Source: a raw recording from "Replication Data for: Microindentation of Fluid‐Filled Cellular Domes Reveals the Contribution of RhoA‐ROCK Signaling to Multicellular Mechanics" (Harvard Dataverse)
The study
Cultured cell monolayers form fluid-filled domes where they lift off the dish. The authors indent domes with a micro-tensiometer to ask what role RhoA-ROCK signalling plays in multicellular mechanics. Cell type and species are not stated; a lab sheet suggests iPSC-derived choroid-plexus-like epithelium (inferred).

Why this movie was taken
It belongs to a permeability assay with 4 kDa dextran, in which nine fields were each recorded twice at '0hr' and twice at '2hr' of Rho activation, with no untreated time-matched control. This is field 1, first of its four recordings, the baseline before Rho activation. Live monolayer in top view. Grey is 488 nm-excited fluorescence, inferred to be dextran; darker areas then hold less dye in the optical section. There is no cell label, domes are not annotated, and the bright specks are unidentified. Single confocal plane, 4x/0.2 NA, 3.04 µm/pixel, field 3.1 mm wide; 8 frames, 78 s apart, 0 to 547 s. Dextran addition time is unknown; no stimulus is recorded during the movie. Contrast is fixed within the movie, with the brightest specks clipped; brightness cannot be compared with other movies.

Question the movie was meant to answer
How is the dextran signal distributed across the monolayer at baseline, and does it change over about 9 min?

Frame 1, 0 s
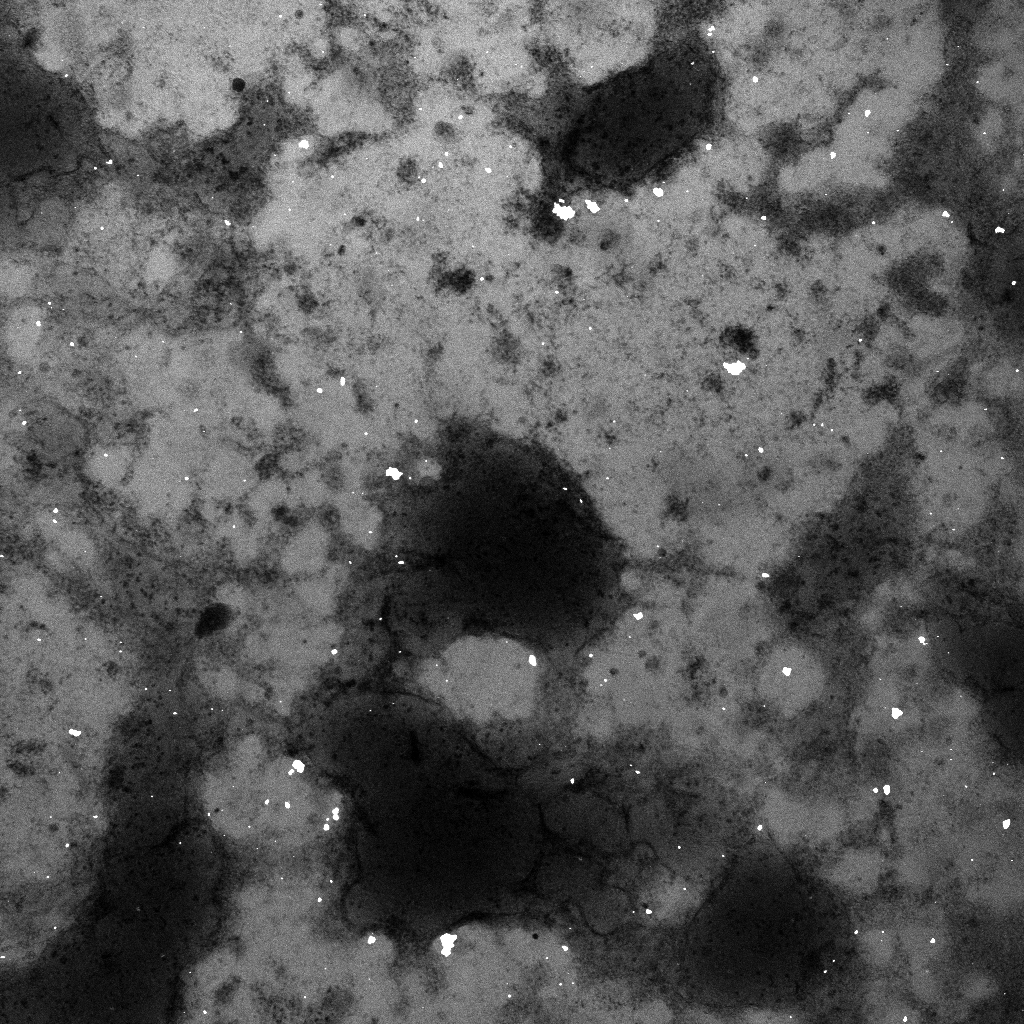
This is a living cell monolayer, possibly choroid-plexus-like epithelium, bathed in what is probably 4 kDa fluorescent dextran. In epithelia generally, tight junctions seal neighbouring cells together while ion transport draws water across the sheet. Where fluid collects underneath, the sheet lifts into a dome, whose shape reflects fluid pressure, adhesion and cortical tension. Dextran this small crosses mainly between cells, so its entry into dome fluid would report junctional leakiness. RhoA, through ROCK, raises actomyosin contractility and could pull on those junctions; this recording is the baseline before Rho activation.

At this moment the sheet holds dye out of some compartments but not others. Broad dye-rich areas surround several dye-poor territories, some roughly half a millimetre across. The rounded ones probably are domes whose fluid has little dextran, implying a fairly tight barrier, but thick cell mounds that displace dye from the optical section would look similar. Fine dark lines winding around the lower territories may be folds or edges of the sheet. Intermediate signal elsewhere could reflect partial dye entry or uneven height, since a single plane cuts the sheet at different levels. The small dark patches are perhaps cell clusters reaching into the plane. One frame cannot reveal whether dextran is moving; that needs the later frames.

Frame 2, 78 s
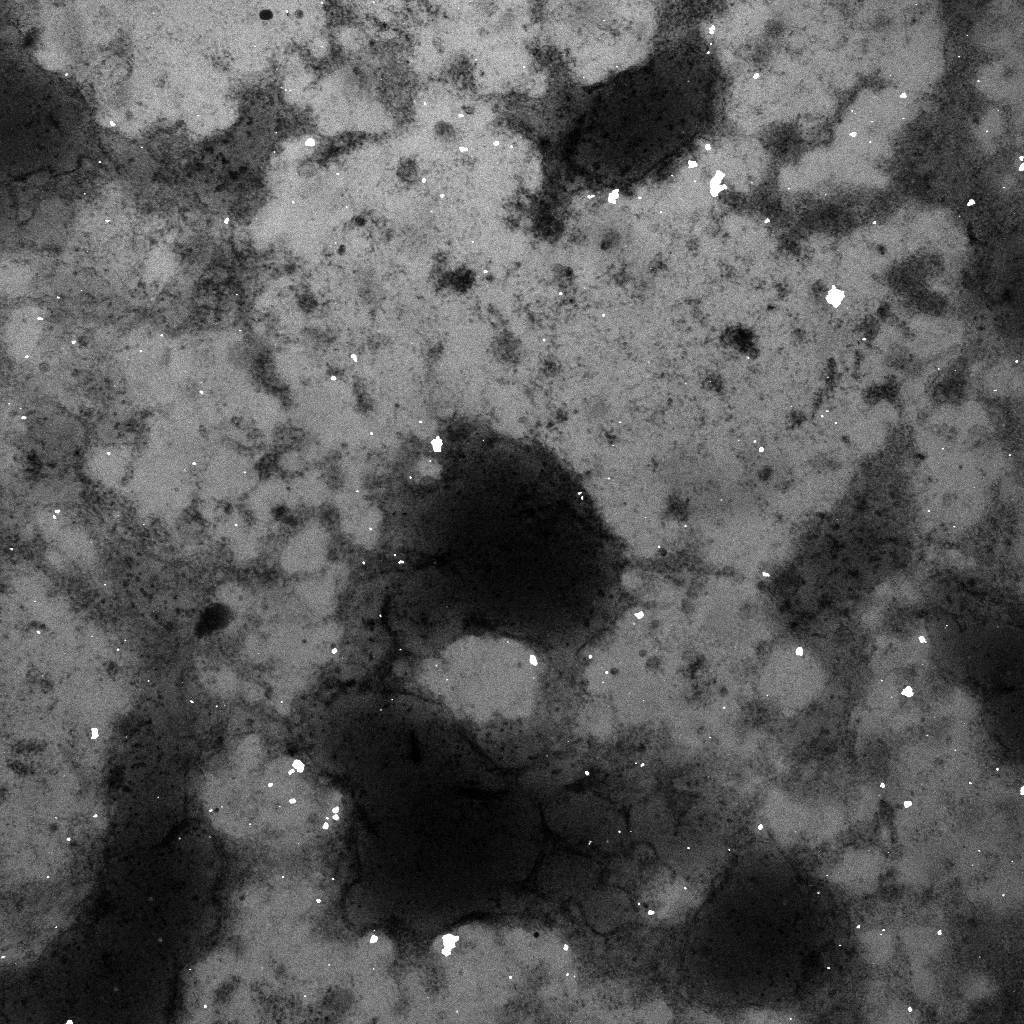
The sheet keeps its dye-poor territories while the fluid around it moves. Several bright specks over the dye-rich areas appear to have drifted roughly the same way, one of the largest by about 0.37 mm if matched correctly, and one small, round dye-excluding body has shifted about 0.23 mm, so it is probably a loose cell or debris. These areas are therefore probably open medium bathing the sheet. Convection or settling could drive the drift; beating cilia are conceivable but untested. An aggregate beside the central dark territory moved about 0.16 mm along its edge, while an equally large one beneath the lower territory and many smaller specks stay put, presumably stuck to cells, as do most of the dark patches, which fits their being attached cells.

The dark territories keep their outlines and show no clear dye filling. Free 4 kDa dextran (about 150 µm²/s in water; PMC3821608) should diffuse roughly 150 µm in 78 s, blurring any open boundary, so the persistent sharp margins imply that a cell layer or solid cell mass separates them from the bath. That fits sealed domes, but still does not rule out mounds.

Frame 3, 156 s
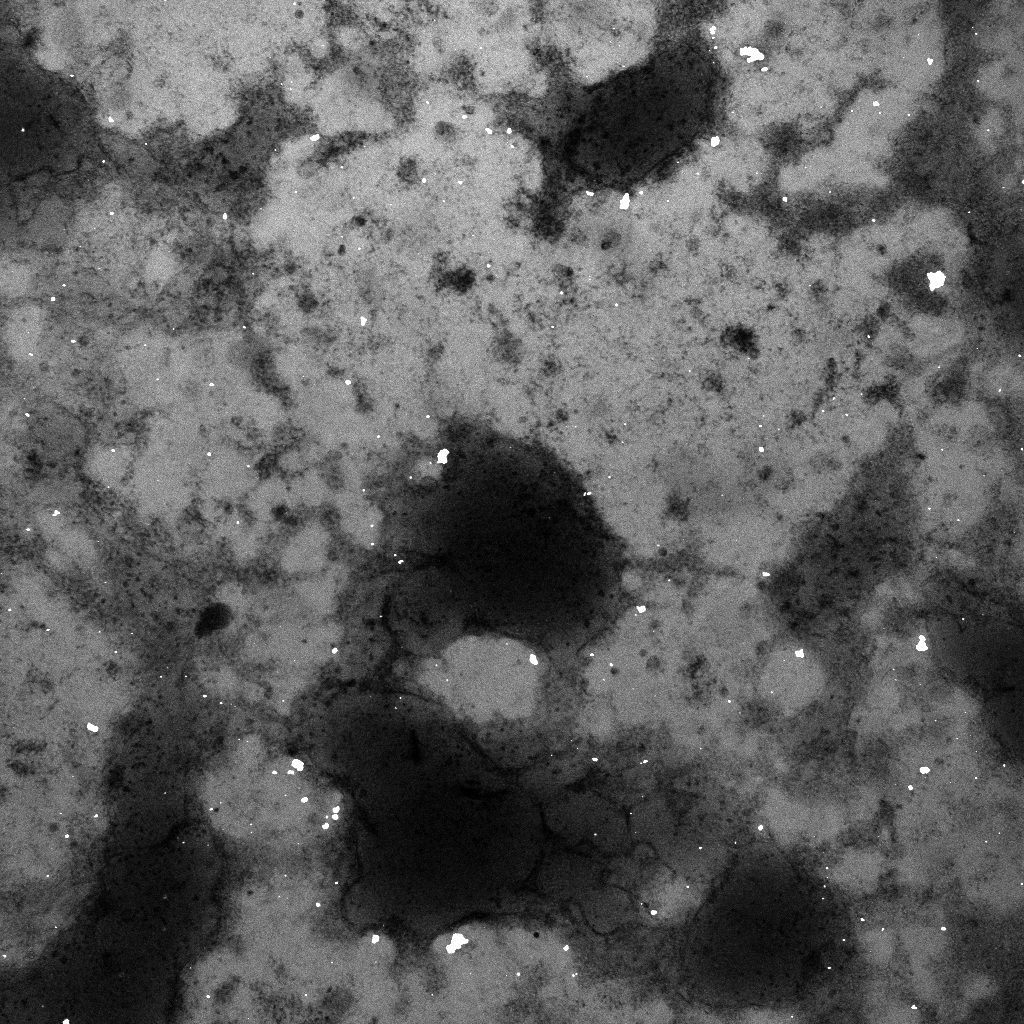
The sheet keeps its dye pattern while the bath continues to move over it. The large speck that was crossing open bath has travelled about another 0.3 mm, roughly 4 µm/s, and now lies over a notched dark patch that stays in place, so the patch is probably attached cells and the speck probably passes above it. Another large aggregate, if matched correctly by shape, went about 0.4 mm in a different direction, while some specks beside dark territories shifted only tens of micrometres. The flow therefore varies locally, perhaps convection steered by the sheet's relief, with some specks slowed near the cells or loosely stuck.

Where it is fastest, such flow would carry dextran about twice as far as diffusion does, replenishing dye above the sheet. Local depletion of the bath is thus an unlikely cause of the dark territories. The dye signal rose about 4% in this interval, in bath and dark territories alike and more toward one side of the field, so dye-richer medium may still be mixing in, or illumination may have drifted. Relative to the bath, the territories' shading barely changed, which fits a barrier or solid cell mass, although slow leakage between cells would be undetectable over 78 s.

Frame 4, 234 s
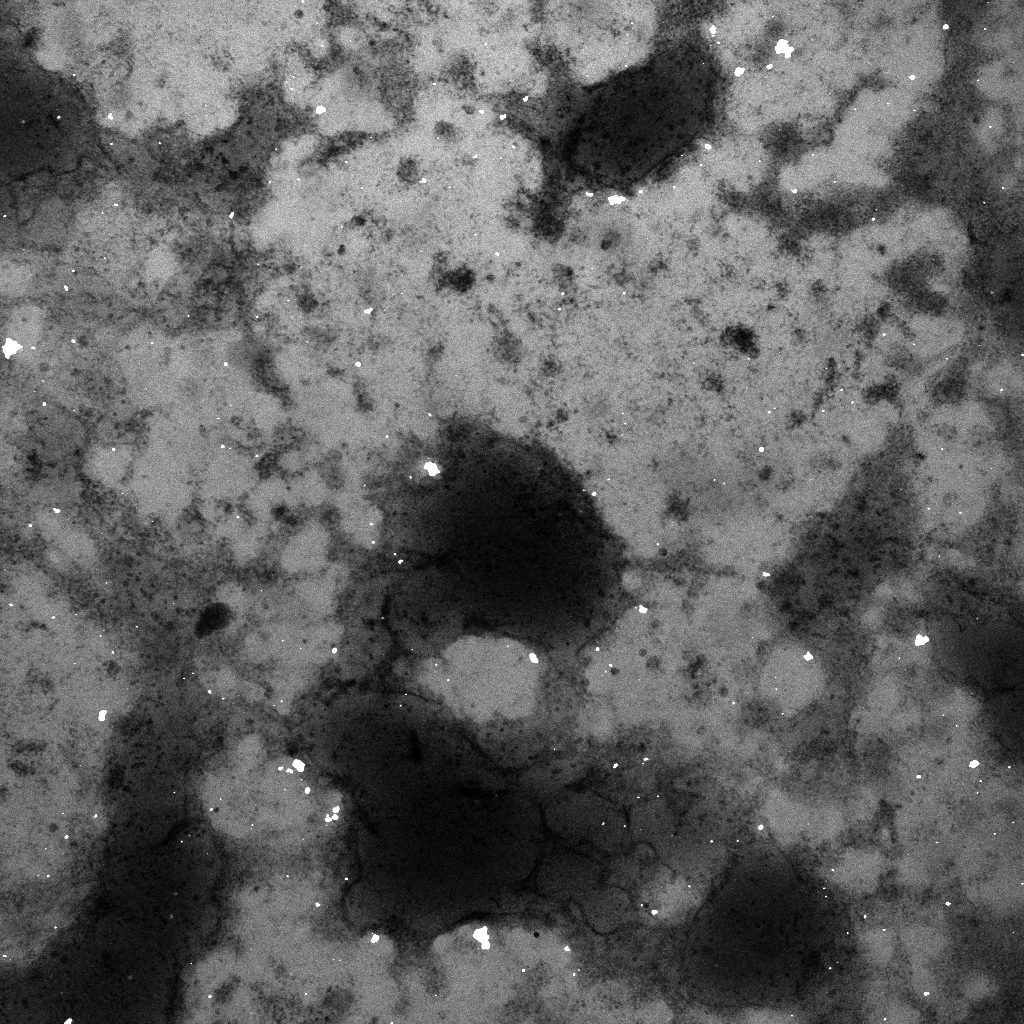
The sheet continues to hold dye out of the same territories while the bath flows over it. The notched patch stays put now that the large speck is no longer above it, which strengthens the reading that the patch is attached cells. That speck probably left the field, and a new aggregate has entered at the opposite side, as a continuing current would allow.

The flow is uneven. Several specks over open bath move roughly 50-100 µm, mostly with the general drift, and the large aggregate beneath the lower dark territory has slid about 80 µm along its edge, so it was not firmly attached. Two aggregates beside the central and upper dark territories creep about 30-50 µm the other way. Raised tissue may be creating local return flow, or those specks may lie at another depth.

Since the start, free 4 kDa dextran could have diffused about 0.3 mm, comparable to the radius of the large territories. The bath signal has meanwhile risen about 9%, from roughly 4% at one side of the field to 15% at the other, and the dark territories have risen in near proportion. Their unchanged margins and fine lines therefore argue against freely open compartments, but slow junctional leakage and solid mounds remain possible.

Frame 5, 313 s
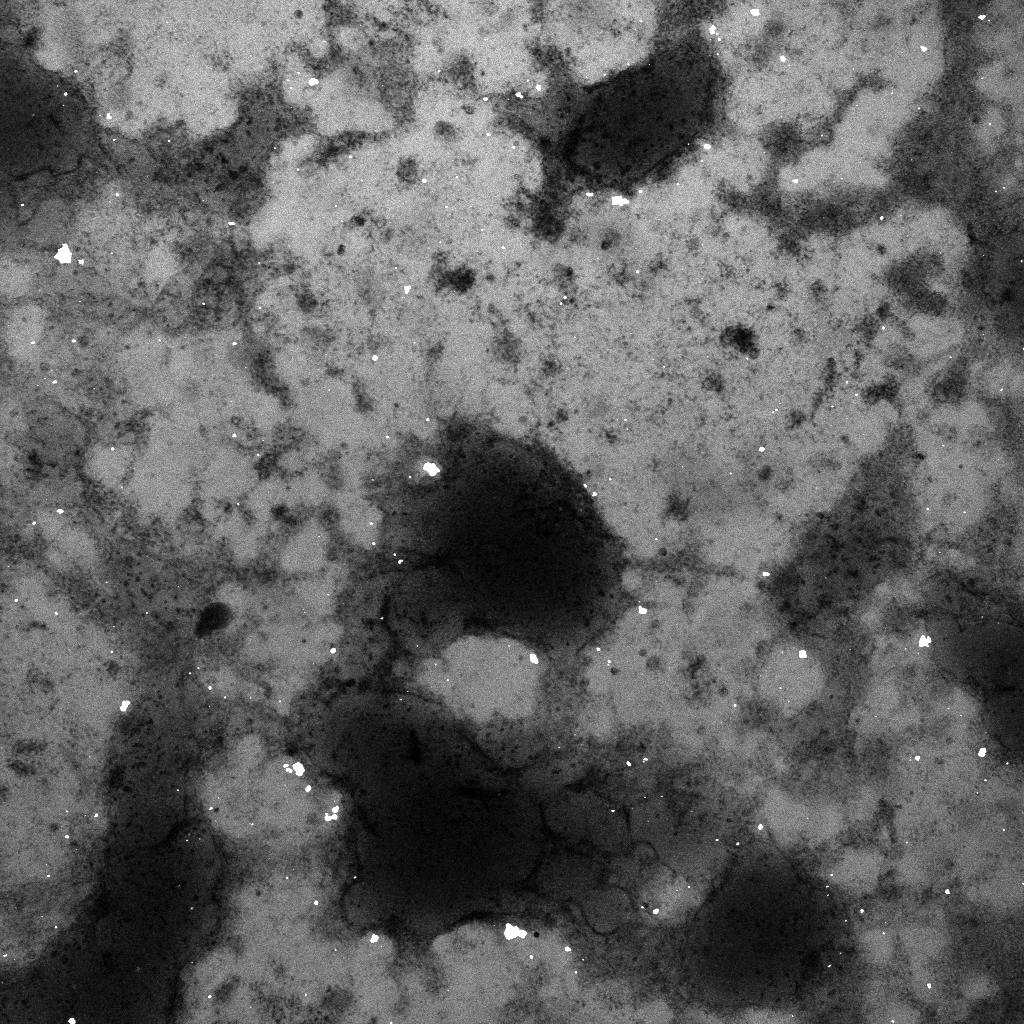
The bath keeps flowing over a sheet that holds its dye pattern. The large aggregate that had just entered has travelled about 0.33 mm, roughly 4 µm/s, close to the speed of the large speck that left the field. It crossed grainy tissue of intermediate signal without visibly disturbing it. At least some of that tissue therefore probably has mobile medium within or just above the thick optical section. Its intermediate signal could then come from averaging cells with bath rather than from dye leaking into trapped fluid, though leakage is not excluded.

Flow remains uneven: other specks over dye-rich areas moved roughly 45-135 µm, and the aggregate beneath the lower dark territory slid another 95 µm along its edge, while the aggregate at the central territory's edge stayed put. The last interval's slow reverse creep has largely stopped, so sustained return flow there looks less likely than loose attachment or local eddies.

The dark territories keep their margins and shading, so still no filling is detectable. Dome and solid mound remain indistinguishable.

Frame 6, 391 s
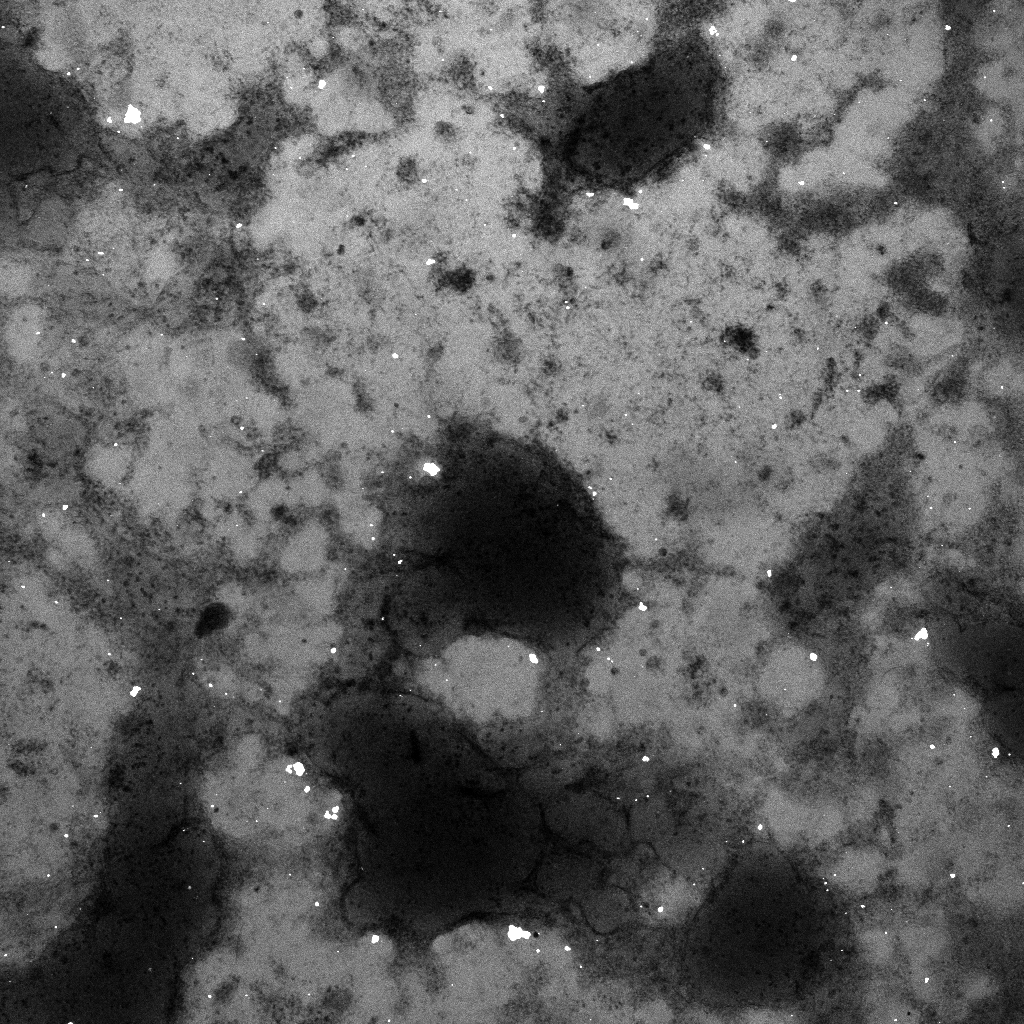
The sheet keeps its dye pattern while the bath flow above it stays uneven. The large aggregate that crossed the grainy tissue has gone about another 0.47 mm, roughly 6 µm/s, faster than in the last interval. Most other mobile specks shifted only about 30-110 µm. Size, height above the cells or local currents could explain the difference.

If its path was fairly direct, the aggregate passed over a dye-poor, grainy band of tissue to reach an open dye-rich area, leaving the band's texture unchanged. Moving medium therefore probably overlies that band too, and its partial darkness could come from cells occupying part of the optical section. Meanwhile the aggregates at the central dark territory's edge and beside the territory below it stayed put, so they are probably caught on the cell surface.

The dark territories again show no detectable filling. Slow paracellular leakage remains possible, and dome versus mound is still unresolved.

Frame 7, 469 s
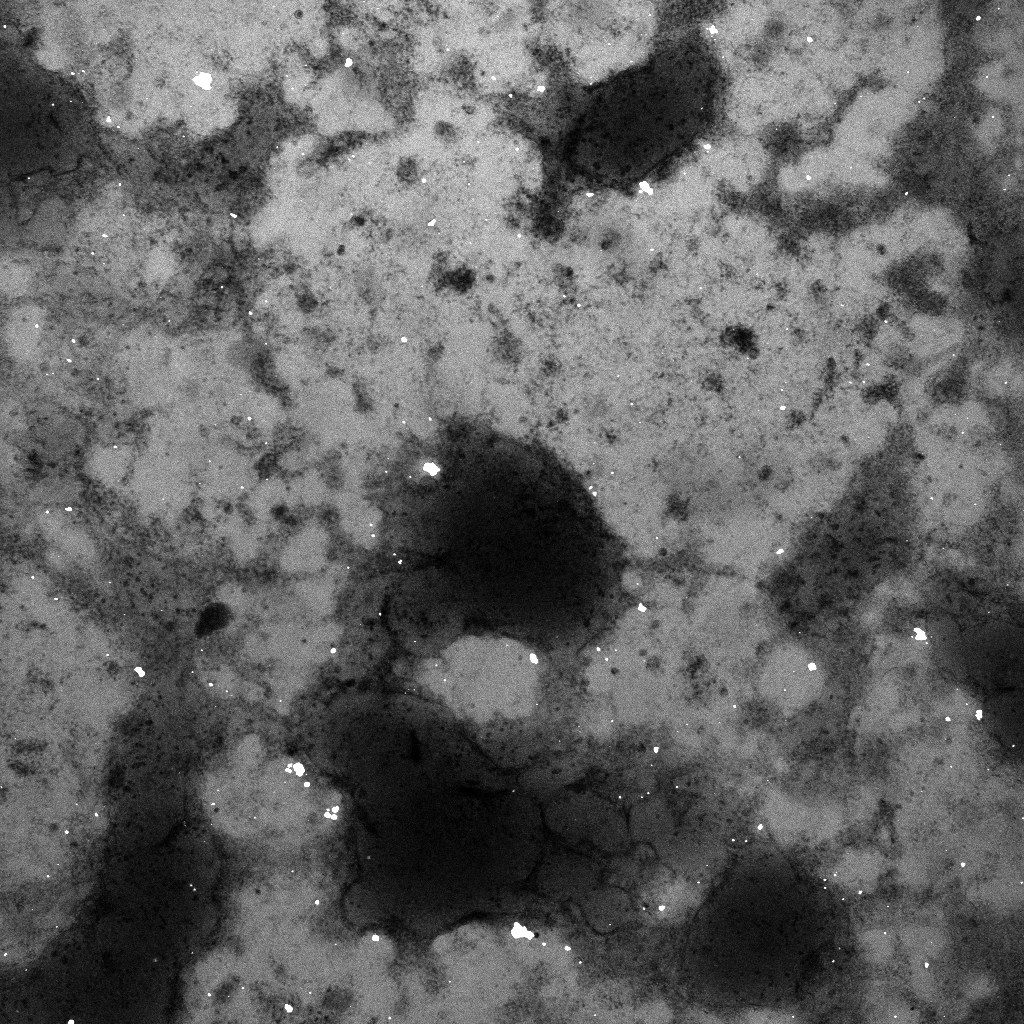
The bath keeps flowing over a sheet whose dye pattern is unchanged. The large aggregate slowed to about 0.24 mm over the interval, roughly 3 µm/s, while other mobile specks in the open bath moved about 50-125 µm, mostly in a shared direction. In two small dye-rich pockets hemmed in by tissue, one speck stayed put and another crept about 30 µm against the drift. The pockets may be hollows sheltered by taller cells around them, though attachment would also explain the stationary speck. The aggregates at the central territory's edge and beside the one below it remain fixed, which supports adhesion to the cells.

Free 4 kDa dextran could by now have diffused roughly 0.4 mm since the start, enough to reach the middle of most dark territories. Their persistent dark interiors, sharp margins and fine lines strengthen the case for sealed fluid or solid tissue. Slow paracellular leakage remains undetected rather than excluded.

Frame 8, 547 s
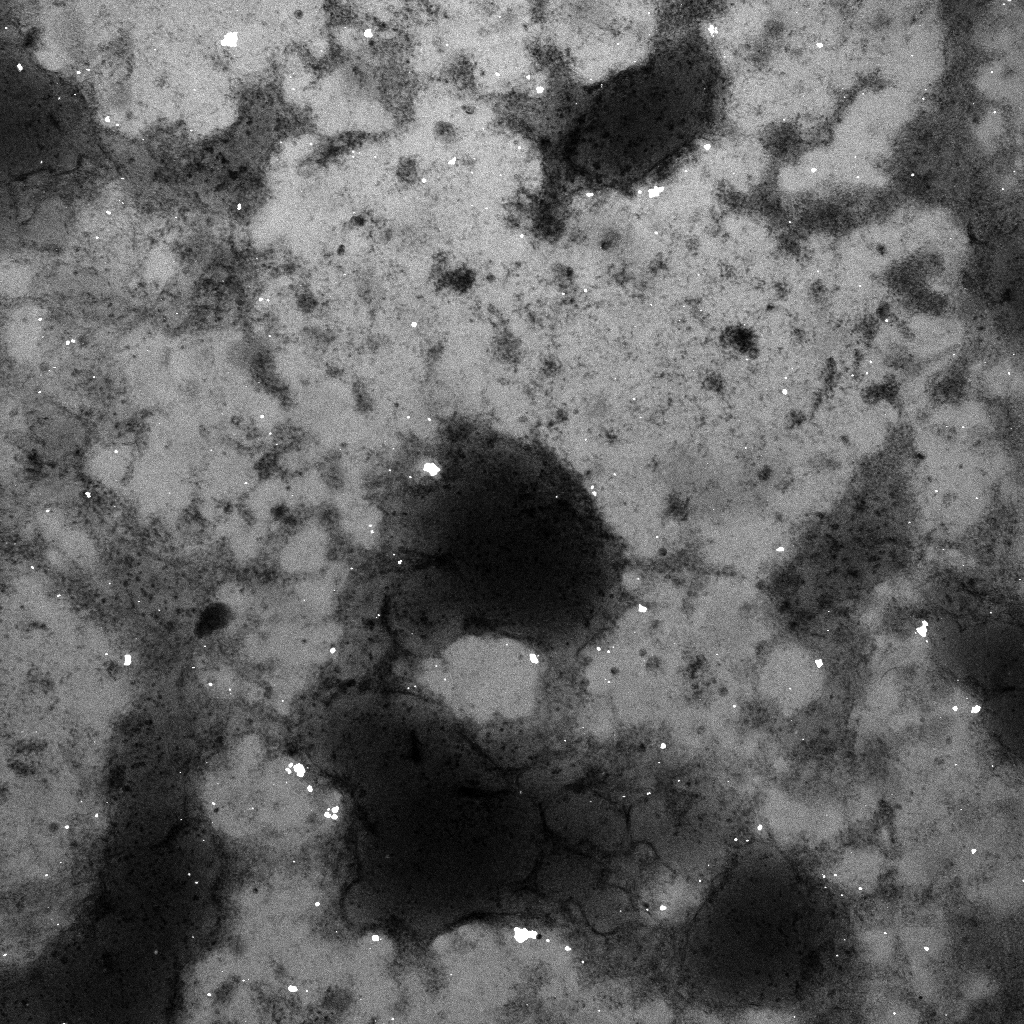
The sheet ends this baseline recording with its dye pattern intact while the bath keeps moving over it, more slowly in places. The large aggregate, if followed correctly, covered only about 0.15 mm, roughly 2 µm/s, its second successive slowdown. Most other drifting specks shifted roughly 20-110 µm, and the aggregates beside the central and lower dark territories stayed put, still fitting adhesion to cells.

A few faint specks within the outlines of dark territories apparently shifted about 20-55 µm. They may be carried by medium above raised tissue or by trapped fluid beneath it, so their motion alone cannot separate dome from mound.

Over about 9 min, the dye signal rose about 12%, from about 5% at one side of the field to 22% at the other, while margins and fine dark lines did not change. The centre of the central territory stayed at about 10% of the nearby bath signal and that of the lower one at about 9%, so any net filling was under about 1% of the bath level. Because the territories brightened with their local bath, the rise probably reflects bath mixing or optical drift rather than leakage. The sheet therefore shows stable, compartmented dextran exclusion at baseline, probably by sealed domes, solid tissue or both. Leakage slower than this window, or entry completed before recording began, remains possible.

